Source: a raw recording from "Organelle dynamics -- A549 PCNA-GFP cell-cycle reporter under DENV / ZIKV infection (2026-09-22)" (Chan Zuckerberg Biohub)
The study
Live A549 human lung adenocarcinoma cells, endogenously tagged with PCNA-GFP, were left uninfected or infected with Dengue or Zika virus at MOI 5 (70,000 cells seeded per well). They were imaged in 3D on the mantis correlative label-free and light-sheet microscope. With this marker, 28 fields were filmed per condition, one well each.

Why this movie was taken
It is one field of the uninfected control (well C2), for comparison with the infected wells; it was not chosen for any event. Left panel: PCNA-GFP fluorescence (white), a cell-cycle reporter of DNA replication foci in S phase. Right panel: label-free phase of the same field, one plane. 91 frames, 30 min apart, from 3 h to 48 h after the other wells were infected; 0.227 µm per pixel; no clock or scale bar is described. Fluorescence is a projection that may not span the cells' whole depth, reduced in size and shown with gamma 0.55 and fixed contrast; the brightest parts can saturate. Bleaching, drift and focus are uncorrected. No channel reports infection, and the machine-predicted nucleus and membrane channels are not shown. Fields of one well can overlap, so they are not independent replicates.

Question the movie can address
How do PCNA signal and pattern, cell division, cell number and cell shape behave over about two days without virus?

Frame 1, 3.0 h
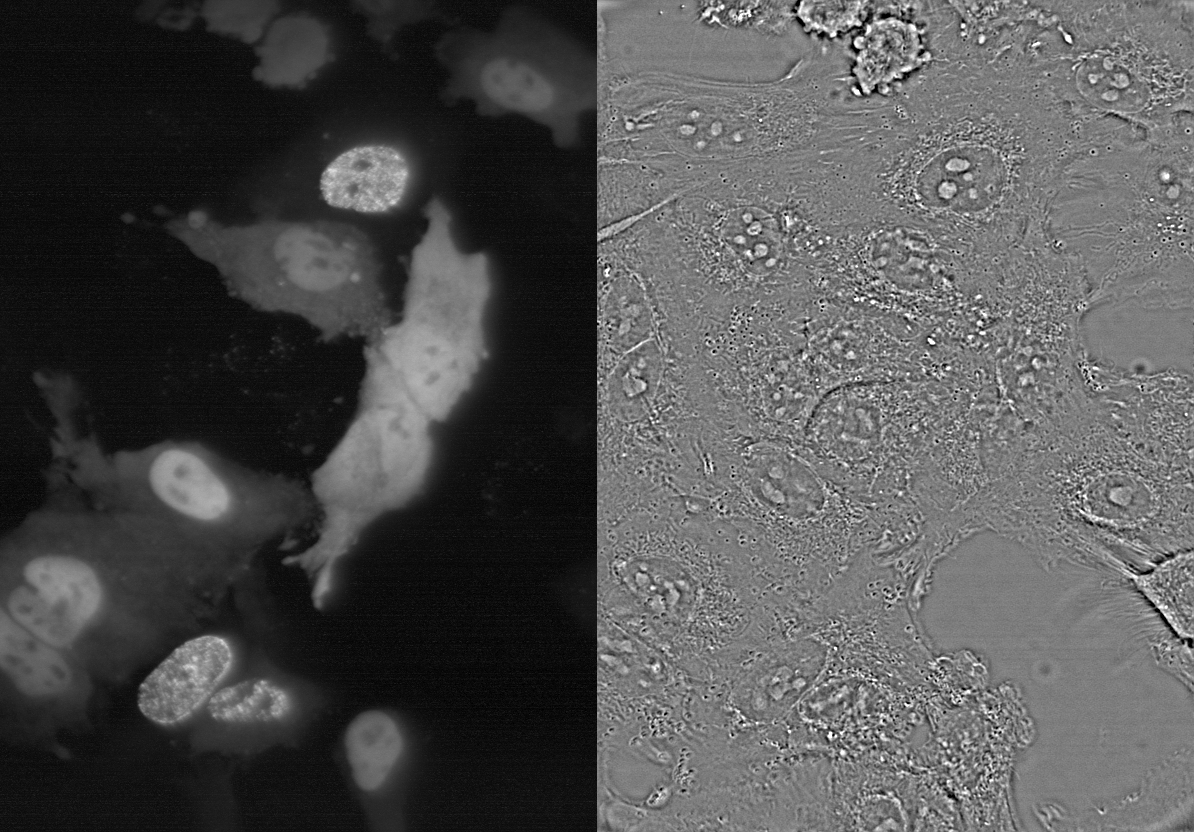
These are uninfected A549 cells, a lung adenocarcinoma line growing as a flat, adherent sheet. PCNA is the ring-shaped clamp that holds DNA polymerases on the template. In other cells it is diffuse in the nucleus in G1 and G2, gathers into foci where DNA is being copied in S phase, and spreads through the cell when the nuclear envelope breaks down in mitosis. Following it for two days gives the baseline cycling against which Dengue and Zika effects can be judged.

The population is now unsynchronised. Three nuclei are replicating: the upper one carries many fine foci. In the lower neighbouring pair, the larger nucleus has foci that also line its edge, suggesting mid-S, while the smaller one has patchy clumps with PCNA-free gaps between them. That could be early S, when only part of the genome is loaded, or late S; one frame cannot decide. Other nuclei hold smooth PCNA that spares the nucleoli, so they are outside S phase, though G1 and G2 cannot be told apart. Two adjoining, spread cells hold nearly as much PCNA in cytoplasm as in nucleus; they may be recent daughters or high expressers with weak nuclear retention.

Several nuclei with clear nucleoli in phase show almost no PCNA-GFP, so expression is uneven and the reporter misses part of the population. The sheet still has open gaps, and the rounded, rough-surfaced cells at one edge could be finishing division or dying.

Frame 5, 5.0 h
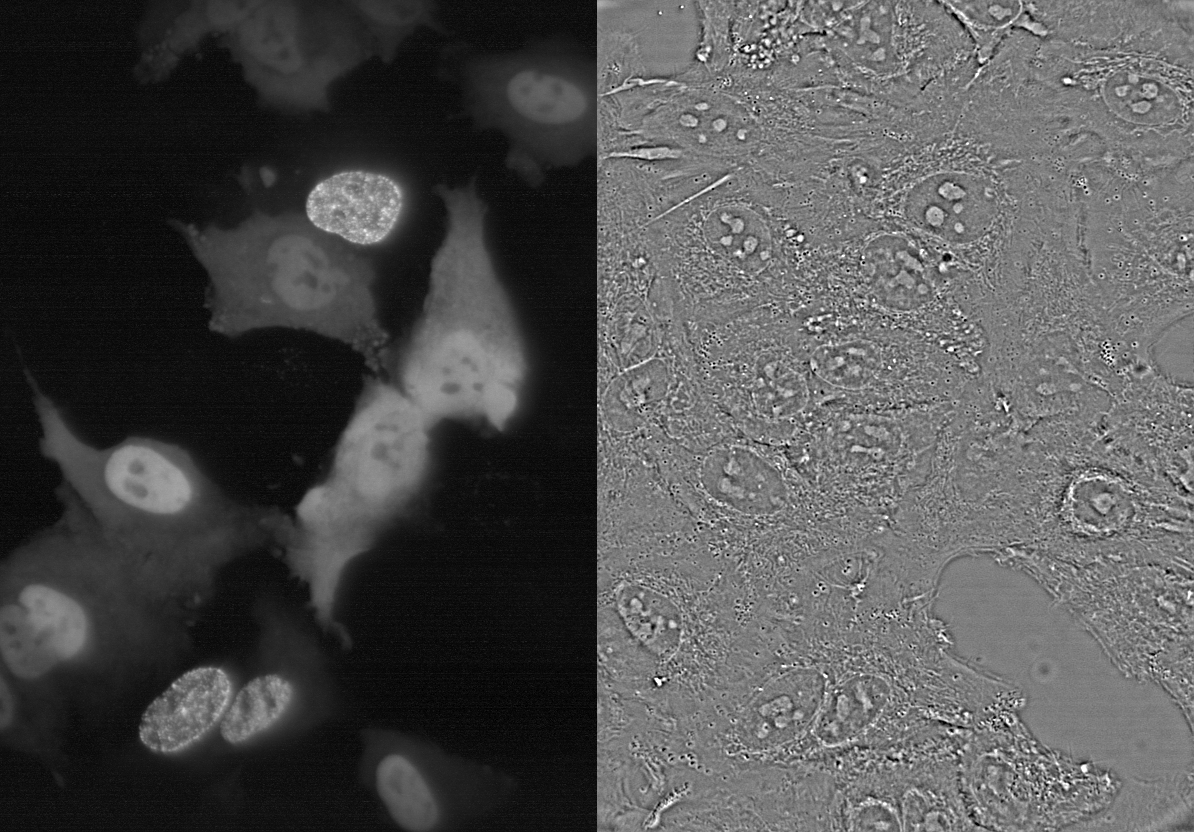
Replication continues in the same three nuclei, as expected, since S phase in human cell lines usually lasts many hours. Their PCNA is still in foci after two hours. In the upper nucleus the foci now crowd closer around the nucleoli, whose dark gaps have shrunk. The smaller nucleus of the lower pair has lost its patchy, gapped look and become evenly and more faintly speckled. That favours early S, with more origins firing and filling the gaps, over a nucleus nearly finished. No smooth nucleus has entered S phase, and no labelled cell visibly divides.

The two spread, high-PCNA cells are pulling apart: their long shared border shrinks to a narrow contact, and their nuclei stand out slightly more. PCNA import after a recent division or thinning cytoplasm could explain this.

The rough, rounded cells at the edge flatten by 3.5 to 4 h and extend lamellae, with at least one nucleus becoming clear, so they were re-spreading, perhaps after mitosis, rather than dying. A cell at the right edge with little PCNA-GFP draws in and is round at 3.5 h, then flattens by 4 h, probably another mitosis. Cells bordering the open gaps also spread inward, narrowing them without needing new cells.

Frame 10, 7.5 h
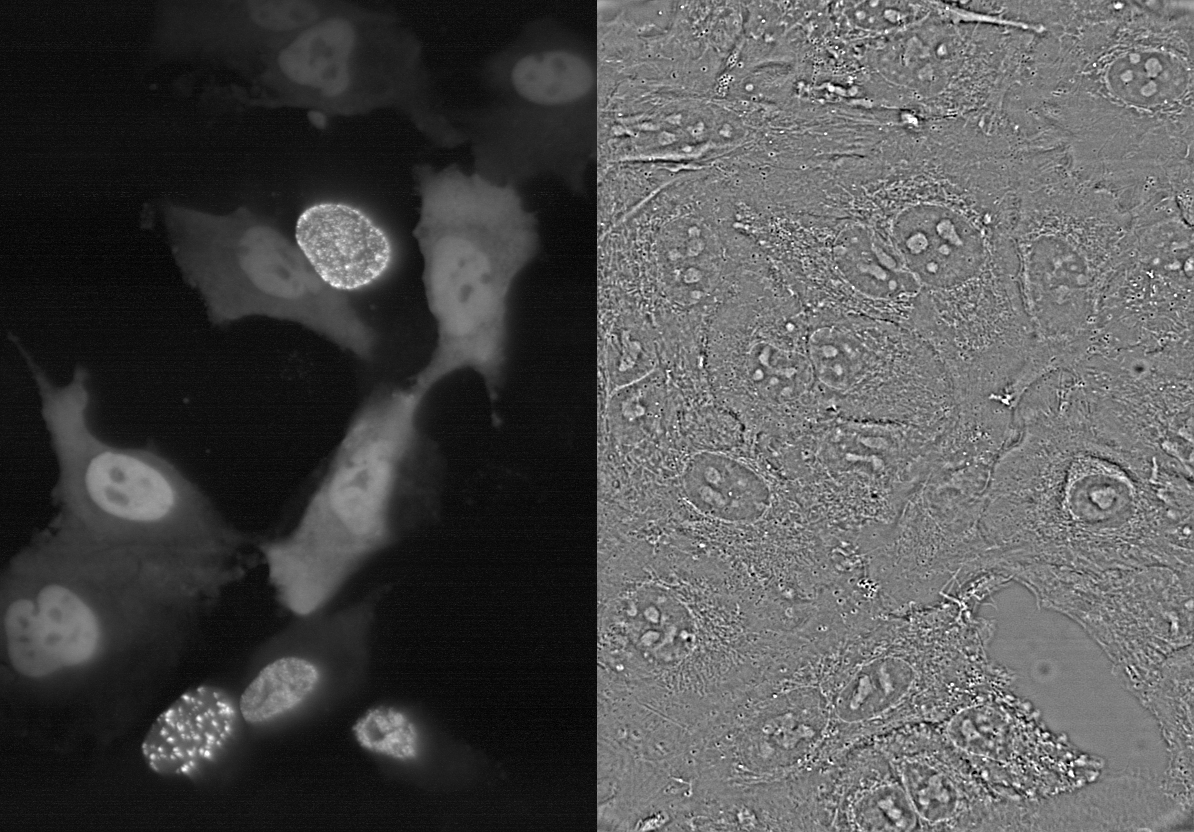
Replication is moving through its programme at different stages in neighbouring cells. The larger nucleus of the lower pair has shifted from many fine foci to fewer, larger, brighter ones, mainly between 6.0 and 7.0 h. This is the usual late-S pattern, when clustered heterochromatin is copied. Its smaller neighbour keeps an even, low-contrast speckle, as when very many small sites are active, so it is probably still in the first half of S phase. The upper nucleus still has many fine foci, now more distinct along its rim, suggesting progress toward mid-S.

A previously smooth nucleus at the lower edge turns patchy between 6.0 and 6.5 h, probably entering S phase. Its clumps leave PCNA-free gaps, much as the smaller neighbour's did at 3 h. The nucleus also becomes more compact, so chromatin condensation could contribute.

The two spread cells crawl farther apart, joined by a thin process. Their cytoplasmic PCNA persists, making delayed import after division less likely. Bordering cells continue closing the gaps, and no labelled cell visibly divides.

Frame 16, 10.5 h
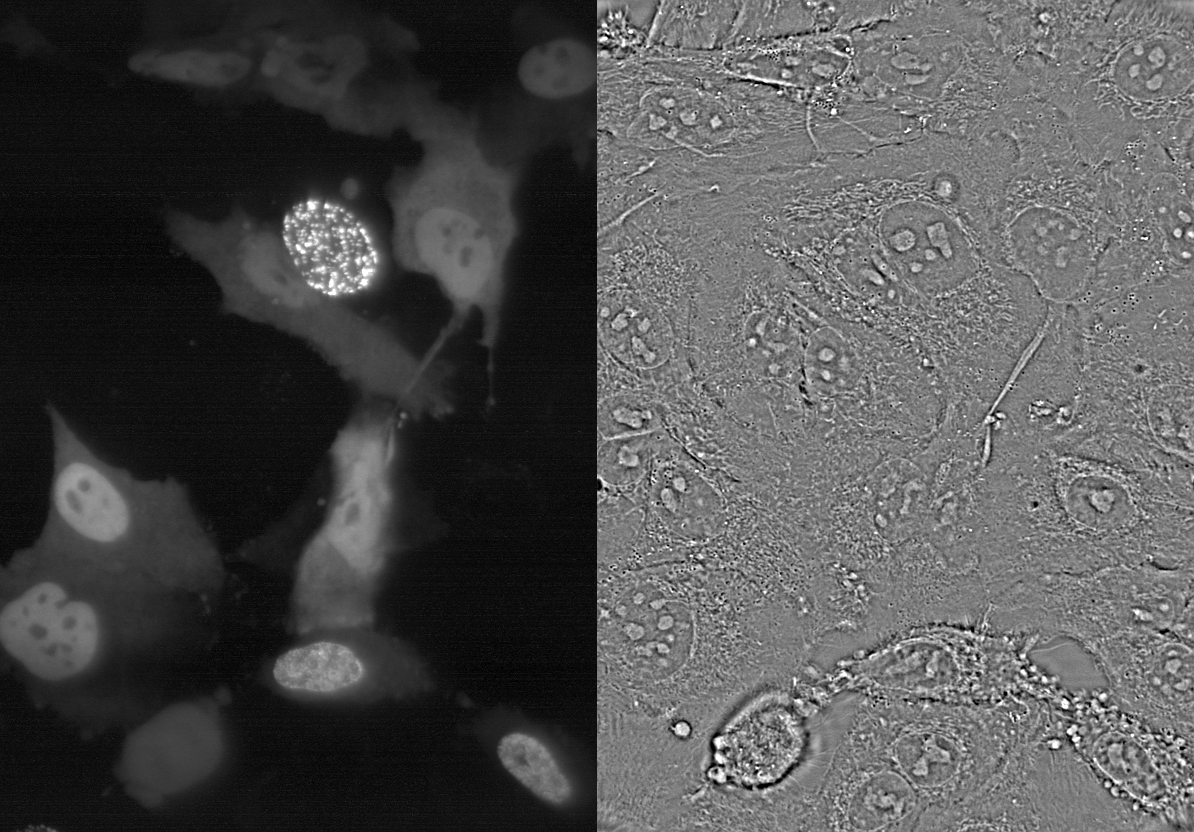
One cell has now gone from late S phase to mitosis. The larger nucleus of the lower pair loses its coarse foci between 7.5 and 8.0 h, leaving only a few specks at the rim, as PCNA unloads when replication ends. It stays smooth, in G2, for about two hours. Its nucleus looks smaller at 10.0 h, and by 10.5 h the cell has rounded up in phase with dim, diffuse PCNA and no nuclear boundary, so the envelope has probably broken down. This supports the late-S reading; division itself is not yet seen.

The upper nucleus gains fewer, larger, brighter foci, moving toward late S. The smaller neighbour remains finely and evenly speckled throughout, consistent with the first half of S phase. The patchy lower-edge nucleus also keeps its granular PCNA, favouring S phase over transient condensation.

Those last two cells crawl and stretch across the open gap, nearly closing it, while the two high-PCNA cells remain linked by a thin, probably retracting, process.

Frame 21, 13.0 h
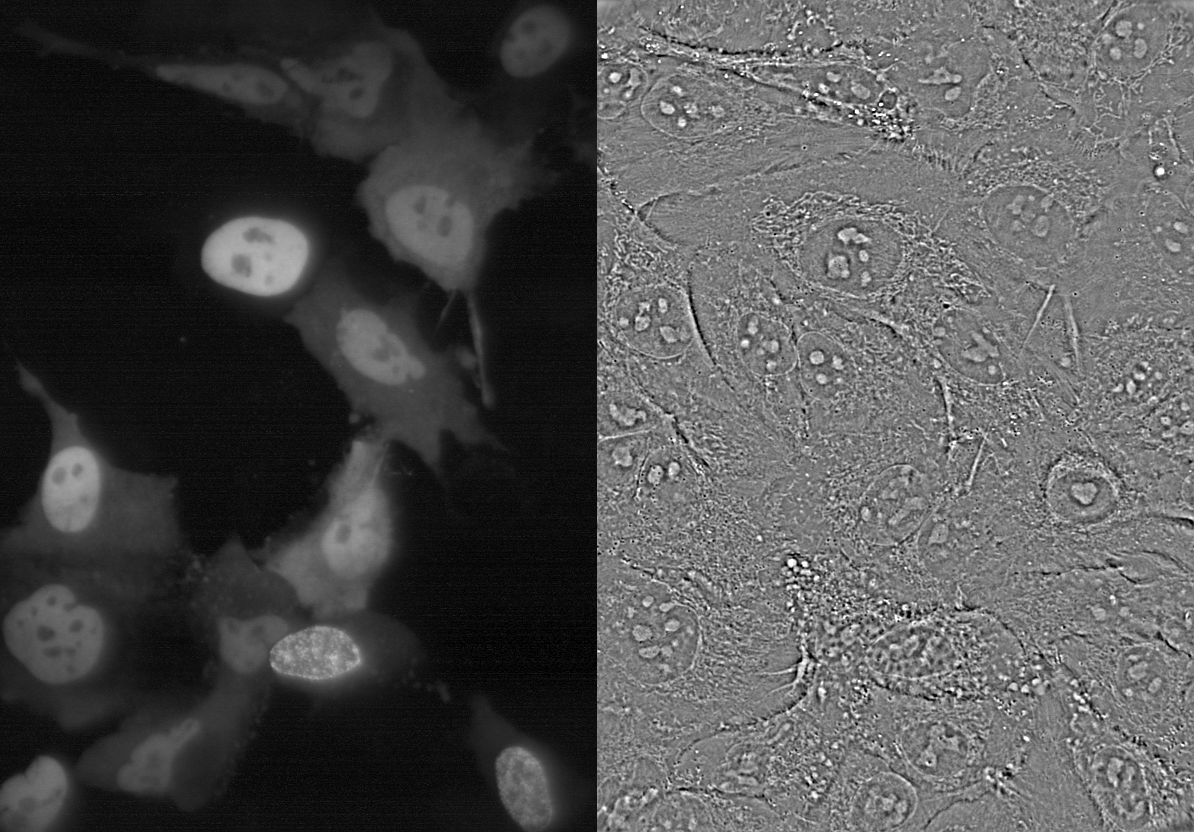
The mitosis expected at 10.5 h is completed. By 11.0 h the rounded cell has become two rounded daughters. They flatten by 11.5 h as PCNA becomes concentrated in their re-forming nuclei, and crawl apart. At 13.0 h they are in early G1, with nuclear PCNA about 2.5 times the cytoplasmic level, up from roughly twofold soon after division. Import is therefore still proceeding two hours after mitosis, yet already exceeds the nearly even distribution in the lower of the two spread, high-PCNA cells, so import delay alone explains that cell poorly.

The upper nucleus finishes S phase. Its foci are fewer and coarser at 11.0 h and gone by 11.5 h, leaving smooth PCNA around the nucleoli, so the clamps have left the DNA. It stays in G2 with no rounding yet. A nucleus entering at the lower left edge loses its foci the same way between 11.5 and 12.0 h.

The two lower nuclei remain granular, still replicating. A cell with little PCNA-GFP at the right edge draws in on retraction fibres at 11.0 h and is replaced by two adjoining cells by 11.5 h, so unlabelled cells divide too. The thin process between the high-PCNA cells breaks up or retracts as they separate.

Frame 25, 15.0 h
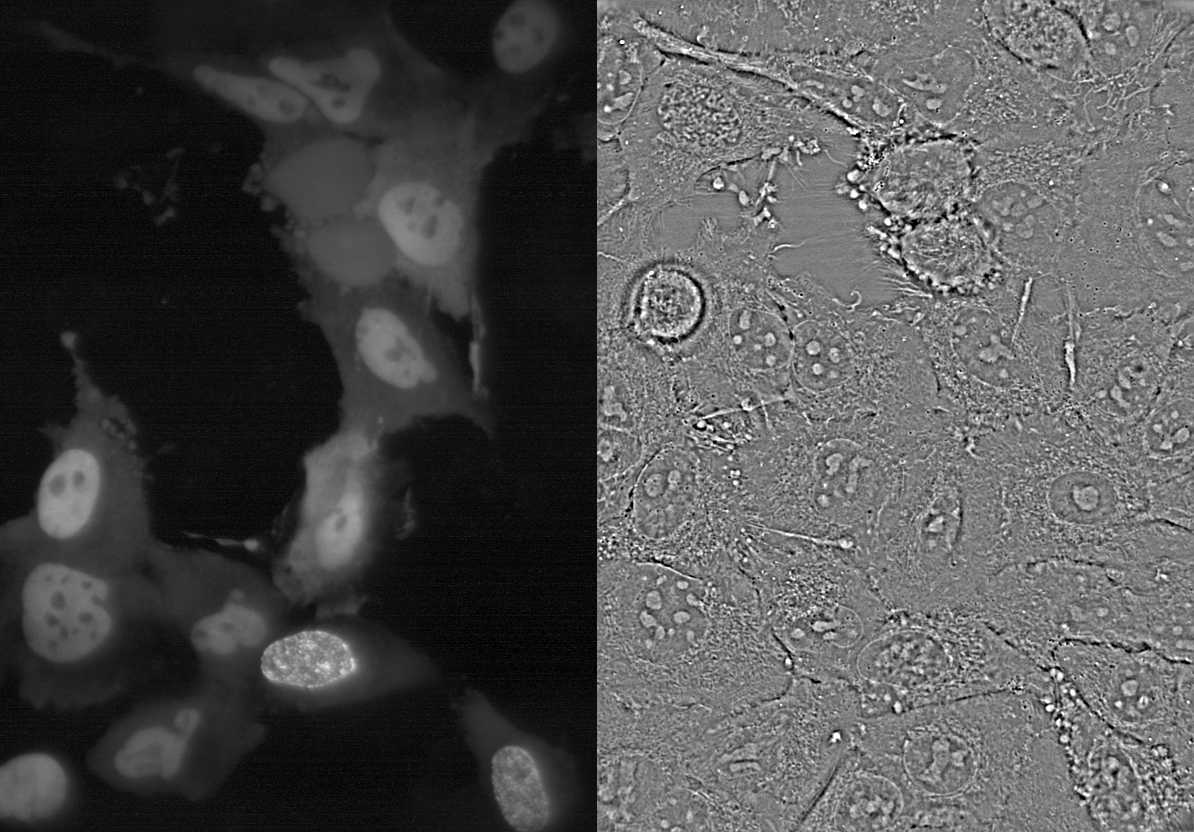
The upper cell now completes the path from S phase to division. After about 2.5 h of G2, close to the first cell's two hours, its nucleus becomes compact at 14.0 h and its nucleoli fade in both channels, as expected in prophase when rRNA transcription shuts down. By 14.5 h the envelope has broken down: PCNA fills the rounded cell evenly but dimly, mostly because the nuclear pool has been diluted, and a faint darker band is probably the metaphase plate. Two daughters are present at 15.0 h, still without bright nuclei. Rounding pulled the cell off its footprint, exposing a bare gap with retraction fibres and remnants.

Cells with little PCNA-GFP cycle too: one at the left edge draws in at 14.5 h and is a sphere at 15.0 h, probably in mitosis, and a neighbour's nucleus turns granular without nucleoli at 15.0 h, possibly prophase.

The smaller nucleus of the original lower pair, now oval and the only one left there, gains coarser, brighter foci, advancing toward late S after at least 12 h of replication. The lower-edge nucleus stays granular.

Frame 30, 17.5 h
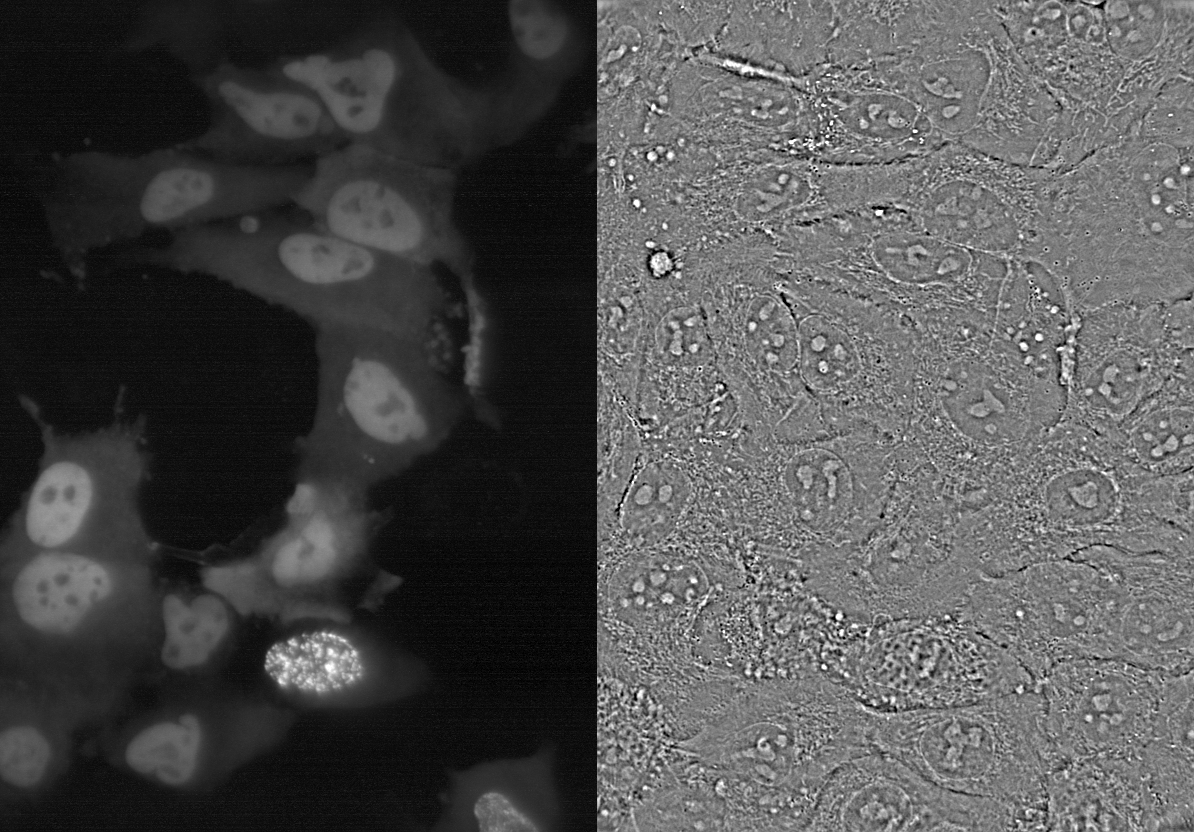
The two upper daughters rebuild their nuclei and move into G1. At 15.5 h their nuclei are small and not quite twice as bright as the cytoplasm; by 17 h nuclear PCNA is about three times the cytoplasmic level, the nuclei enlarge and nucleoli reappear, as import and rRNA synthesis resume. They also elongate into the bare gap and, with their neighbours, cover it by about 17 h, repairing the space that mitotic rounding opened. This import within two hours makes delayed re-entry unlikely for the central spread cell, whose cytoplasm remains bright.

The labelled cell at the lower left edge, which lost its S-phase foci at about 12 h, passes through mitosis: by 16.5 h it is rounded, with dim, diffuse PCNA and retraction fibres, and a nucleus re-forms by 17.5 h. Its G2 was about 4 to 4.5 h, twice that of the other two cells. Only one daughter is identifiable. The low-PCNA neighbour suspected of prophase rounds with its chromosomes gathered at 15.5 h and has flattened by 16.5 h, supporting mitosis; the cell beside it re-spreads too.

The smaller nucleus of the lower pair gains still coarser, brighter foci, now clearly late S. The lower-edge nucleus stays granular as it shifts toward the edge of view.

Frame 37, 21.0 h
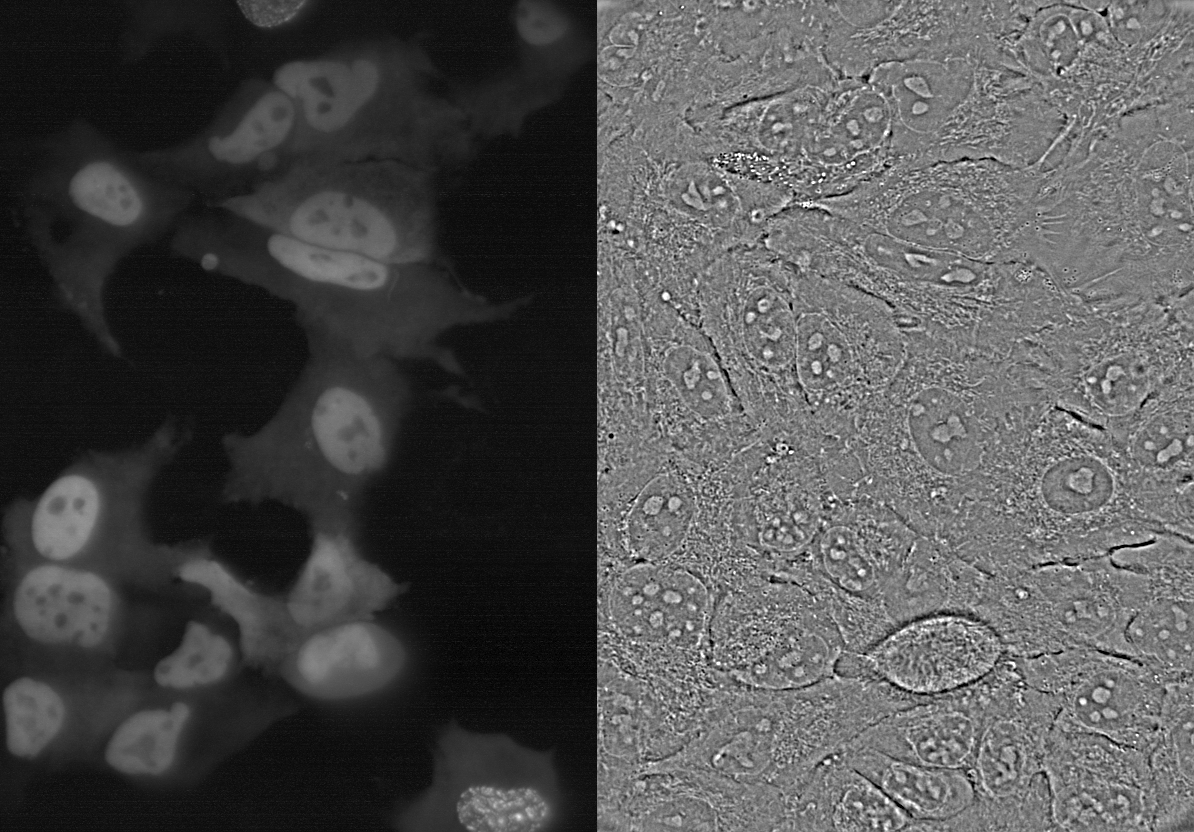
The smaller nucleus of the lower pair finishes S phase after at least 15 h of visible replication. Its coarse foci are still bright at 18.0 h, but by 18.5 h PCNA is smooth with only a few rim specks, so the last clamps have unloaded within about half an hour. G2 lasts roughly 2 to 2.5 h, as in the first two cells. At 21.0 h the cell rounds up, its nucleoli are lost in phase, and PCNA spreads into the cytoplasm while a brighter nuclear region persists, suggesting that the envelope is just breaking down.

Cells with little PCNA-GFP divide too. A central one has clear nucleoli at 18.5 h, loses them at 19.0 h, aligns its chromosomes on a plate in a rounded cell at 19.5 h and is two rounded daughters at 20.0 h; by 21.0 h they have flattened and regained nucleoli. Near the lower edge, two cells that draw in at 19.0 h give a cluster of small rounded cells at 19.5 h, whose four nuclei re-form by 20.5 h.

The granular lower-edge nucleus gains coarser foci, suggesting later S phase. A speckled, replicating nucleus enters at the top.

